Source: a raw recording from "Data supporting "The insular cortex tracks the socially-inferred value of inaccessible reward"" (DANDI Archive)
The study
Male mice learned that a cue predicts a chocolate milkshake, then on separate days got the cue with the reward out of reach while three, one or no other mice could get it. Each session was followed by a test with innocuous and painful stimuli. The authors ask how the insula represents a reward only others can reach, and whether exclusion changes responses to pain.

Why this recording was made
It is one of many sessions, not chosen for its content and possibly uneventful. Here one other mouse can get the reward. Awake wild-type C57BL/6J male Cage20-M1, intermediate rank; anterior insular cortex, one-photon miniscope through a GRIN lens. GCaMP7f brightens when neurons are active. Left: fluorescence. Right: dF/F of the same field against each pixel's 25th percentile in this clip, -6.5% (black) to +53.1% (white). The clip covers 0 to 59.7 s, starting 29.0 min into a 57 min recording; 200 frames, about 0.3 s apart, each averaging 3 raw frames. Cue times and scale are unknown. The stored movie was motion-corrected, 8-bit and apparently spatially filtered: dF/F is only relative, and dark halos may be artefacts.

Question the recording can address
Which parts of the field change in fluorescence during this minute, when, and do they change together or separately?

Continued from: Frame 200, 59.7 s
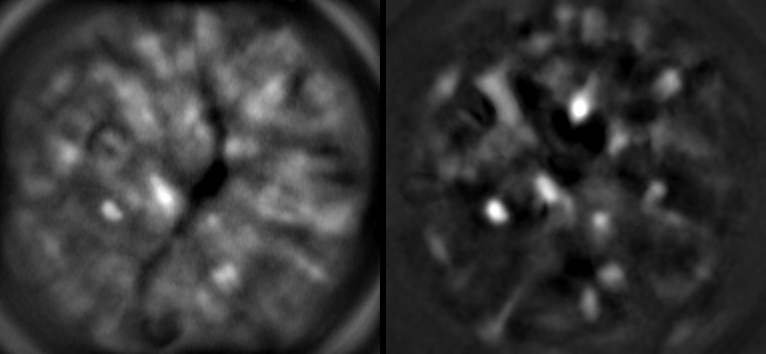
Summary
GCaMP7f reports calcium entering anterior insular neurons as they fire. In mouse visual cortex its signal halves within about 1.2 s at most [PMC10060165], but here sources that rise in under a second still take roughly 2-10 s to halve. The same slow fall appears in other recordings of this dataset. Repeated firing, slow calcium clearance or blurred neuropil could each cause it, so a ramp or fade does not by itself reveal a changing firing rate.

The minute opens with a cluster near the upper vessel active (0.0 s), and this fades over several seconds. Activity then moves through different units: sources beside the trunk (6-13 s), the elongated source at the cluster's outer edge (leading from 14.4 s, peak 15.6-15.9 s), and a source beside the upper vessel that climbs to about 25.5 s and holds until about 34 s. Outer-flank neurons lead next (35.4-42.3 s). Separated units join over 46.8-48 s, trunk-side somata lead by 53.7-56 s, and another source beside the upper vessel becomes the brightest by 58.5 s.

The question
The movie answers this partly. Change is widespread but patchy, on both sides of the vessel, and mostly separate: the activity pattern keeps a correlation of only about 0.3 with itself after 10 s and none after 20 s. Among 82 sources, at most about 13% start upward within a second or so (near 36.9 s), no more than independently timed sources would give. Co-starts of 15-20 sources would have been detected; smaller groups could be missed. Looser clusters of onsets occur near 15 s, 34.2-38 s and 46.8-48 s, the second with a tiny image shift, while other units fade.

A field-wide rise cannot be judged: the field's mean brightness is constant to about 0.3%, so filtering has probably removed shared background, which is normally large in such recordings [PMC5871355]. Source boundaries, cell counts and correlations remain uncertain because of blur and halos. Without cue times, nothing here links the changes to reward or exclusion.

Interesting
1. The source beside the upper vessel holds high fluorescence for roughly 8-10 s (25.5-34 s), longer than most signals here take to halve, and a source at about the same place was bright at 0.0 s. This could reflect persistent firing sustained by local excitation or bodily input. But its centre slides by about 40% of its width, so two overlapping cells may be involved. Confidence is moderate for persistence and low for one cell or for cause. Test it with two-photon imaging or electrophysiology, alongside licking, breathing and heart rate.

2. The elongated source at the cluster's outer edge rises near 1, 9 and 15 s. A slow rhythm is possible, but three rises are too few, so confidence is low. Test autocorrelation across the full recording against shuffled traces.

3. Close neighbours beside the trunk diverge (19.8-22.8 s, 56-57 s), suggesting that intermixed neurons receive different inputs; in other work insula cells with opposite social responses are intermingled [PMC7529241]. Confidence is low to moderate, because sources about one to two soma-widths apart tend to be anticorrelated in all four recordings examined, as a spatial filter would produce. Re-extract traces from unfiltered data with demixing, then compare correlation with distance; projection-specific labelling could show whether the neighbours belong to different pathways.

